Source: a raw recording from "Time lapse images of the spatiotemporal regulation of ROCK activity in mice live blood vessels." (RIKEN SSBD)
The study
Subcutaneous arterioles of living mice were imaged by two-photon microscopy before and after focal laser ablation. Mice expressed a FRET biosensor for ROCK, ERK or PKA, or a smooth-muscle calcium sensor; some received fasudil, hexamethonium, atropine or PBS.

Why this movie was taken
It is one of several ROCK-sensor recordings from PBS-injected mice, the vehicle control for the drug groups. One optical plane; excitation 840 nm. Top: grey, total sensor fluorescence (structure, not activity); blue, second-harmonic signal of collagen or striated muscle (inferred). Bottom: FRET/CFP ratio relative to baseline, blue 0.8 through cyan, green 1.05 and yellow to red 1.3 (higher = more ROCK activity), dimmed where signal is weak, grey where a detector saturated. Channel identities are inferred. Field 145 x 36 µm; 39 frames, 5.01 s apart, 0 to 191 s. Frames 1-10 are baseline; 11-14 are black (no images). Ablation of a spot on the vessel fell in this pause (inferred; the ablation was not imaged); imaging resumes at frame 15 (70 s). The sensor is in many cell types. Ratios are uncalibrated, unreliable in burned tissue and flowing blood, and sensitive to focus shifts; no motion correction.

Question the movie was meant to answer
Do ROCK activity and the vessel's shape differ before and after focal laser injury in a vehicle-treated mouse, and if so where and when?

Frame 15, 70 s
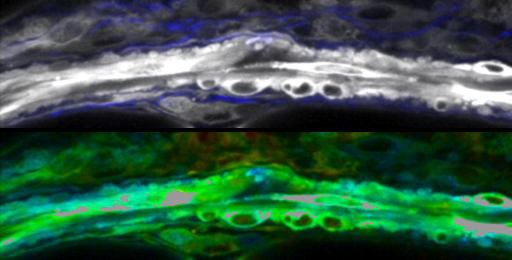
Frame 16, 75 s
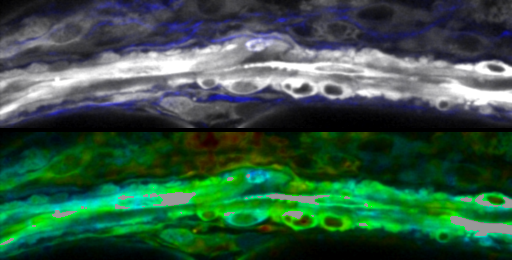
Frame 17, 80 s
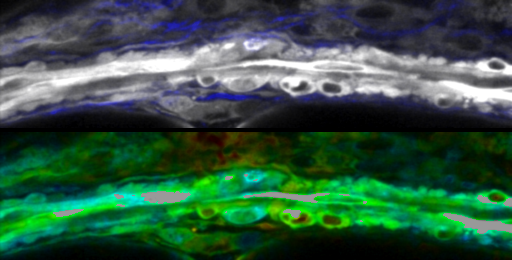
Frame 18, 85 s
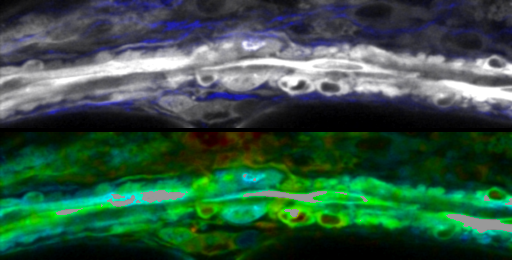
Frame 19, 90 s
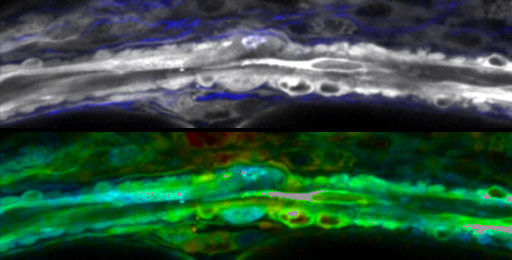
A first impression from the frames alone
A cell on the opposite wall loses its nuclear barrier after injury, then reads persistently low while its neighbours stay intact. Seen: at 70 s this cell has a dark nucleus. The nucleus fills over about 25 s, the outline vanishes, and the cell then stays uniformly low in ratio to 191 s beside warmer lining. Adjacent nuclei stay dark. Inference: this is delayed single-cell death across the lumen. The sustained low ratio could mean ATP loss with sensor dephosphorylation, or sensor cleavage, and not regulated ROCK inactivation. The laser presumably did not target this wall, so cavitation, calcium overload during closure, or the beam path could be responsible. Against a section shift: only one nucleus fills, and it fills monotonically.

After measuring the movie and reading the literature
A bystander vessel-wall cell fails after laser injury
After a laser shot to one side of a tiny artery, one cell on the facing wall lost the barrier around its nucleus within about ten seconds of when imaging resumed and then showed a lastingly low sensor reading, which suggests, but does not prove, that it was dying.

No dye, z-stack, raw channel or dead sensor is available, so death and its cause are untested; what follows is seen unless marked inferred.

A healthy cell in this wall looks like a bright ring around a dark hole, because the sensor stays out of the nucleus. When imaging resumes, one lower-wall cell about 12-14 um across the nearly closed lumen shows such a ring. Within two frames the hole is gone: nuclear signal goes from 0.37 of the rim at 70 s to 0.82 and 0.97 at 75 and 80 s, and shifting the measuring spot does not change this. The first reader's 25 s describes the fading outline. Tissue beneath moves less than a pixel meanwhile. Of two neighbours measured throughout, one nucleus stays dark; the other is dark at first but flattens and loses contrast after 146 s, with a normal-to-high ratio.

The cell's ratio falls from about 1.0 at 86 s to about 0.90, while the lining above it rises and the distant wall is flat. It then dims and a bleb-like dot appears. The images are single planes at every recorded time, so no projection or frame averaging made this; smoothing, fixed contrast and early saturation limit the numbers, and a tilt in the plane is not fully excluded.

Filling with a low ratio occurs in 2 of 5 other movies, one cell each. Only one is on the facing wall: in 05, beside a lumen-wide bubble-like cavity, the ratio falls from 1.05 to 0.88 by 86 s with the nucleus sealed, and filling starts near 136 s. The other, in 200617, is at the wound edge and noisy. Negatives in 200707_02 and fasudil are by eye, and 191128 cannot be scored.

Order of events: ratio loss before filling is firm in 1 of 3 cells. The opposite order here is weak, because the cell already diverges from its neighbours while it fills.

The best reading, inferred, is collateral injury of single wall cells near the shot, with the low ratio reflecting energy or kinase failure or sensor damage. Known work makes it unsurprising: laser focus 10 um away harms some cultured cells, and nuclear membranes can leak before the outer membrane in necroptosis. The source paper was not found. The practical use is that low-ratio cells near or facing a wound should not be read as low ROCK activity without a viability check.

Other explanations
1. Section change out of the nucleus (about 12%): planes differ between baseline and 70 s and after 140 s, and only one post-injury frame shows the clear dark nucleus. Against: stable tissue in frames 15-20, N3 stays dark, and a section change alone does not give a lasting low ratio.
2. Nuclear-transport or pore failure in a stressed, surviving cell (about 13%): fits filling. Against: no recovery by 191 s, slow dimming; recording short.
3. Regulated ROCK inactivation (about 5%): cannot explain filling. In 05 the ratio falls about 50-60 s before filling, so as an early step there it is not excluded.
4. Mixing-in of nuclear sensor as the cause of the low ratio: disfavoured, since in 05 the rim falls while the nucleus is dark, and here the nucleus read high, not low, at 70 s (1.127).
5. Cause of the hit (cavitation or bubble, heat, stray beam, calcium overload) is not separable.

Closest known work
Nearest opened: PMC6551708, cultured L929 cells in necroptosis: nuclear HMGB1 moves to the cytosol before the plasma membrane ruptures. Same: nuclear barrier fails as a cell dies, live imaging with a FRET sensor. Different: culture, induced necroptosis, opposite direction of movement, MLKL sensor whose ratio rises.
PMC9643501 (opened): femtosecond laser 10 um from cultured cells; at 300 nJ 4 of 13 bubble-contacted cells took up trypan blue, attributed to cavitation force, not bubble contact. Same: some cells at about 10 um are hurt. Different: culture, no nuclear or FRET readout.
PMC9205398 (opened): in vivo two-photon pericyte ablation, probably necrotic; off-target shots sometimes dim neighbours without death. Different: capillaries, no nuclear readout.
PMC7383902 (opened): FRET intravital review; the passages retrieved have nothing like it.
PMC11406265 (not opened, abstract only): capillary laser injury, upstream constriction.
Left as new: only that it is seen in a facing-wall cell of a living arteriole, with a kinase-sensor readout.

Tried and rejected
The first tracking drifted off the target after about 140 s; corrected in a check. Order test with ROI shifts and neighbour references: it came out against a secure 'barrier first' order in the main movie. Target minus mean of neighbours was -0.02 to -0.05 in baseline frames, then about -0.06, -0.06, -0.07, -0.08, -0.10, -0.14 at 70, 75, 80, 86, 91, 96 s (from a check values), so divergence and filling overlap. In 05 the 'ratio first' order survived ROI shifts, and the left lower wall stayed at 0.96-0.99 meanwhile. Saturated pixels near the target are 7% at 70 s, 2% at 75 s, 0 afterwards, so saturation may bias the first values. Separate CFP and FRET traces were impossible. Cell-area tracking was too threshold-dependent for swelling claims. Movies 190209_1a and hexamethonium were not opened (limit of five). Searches in checks found little of relevance.

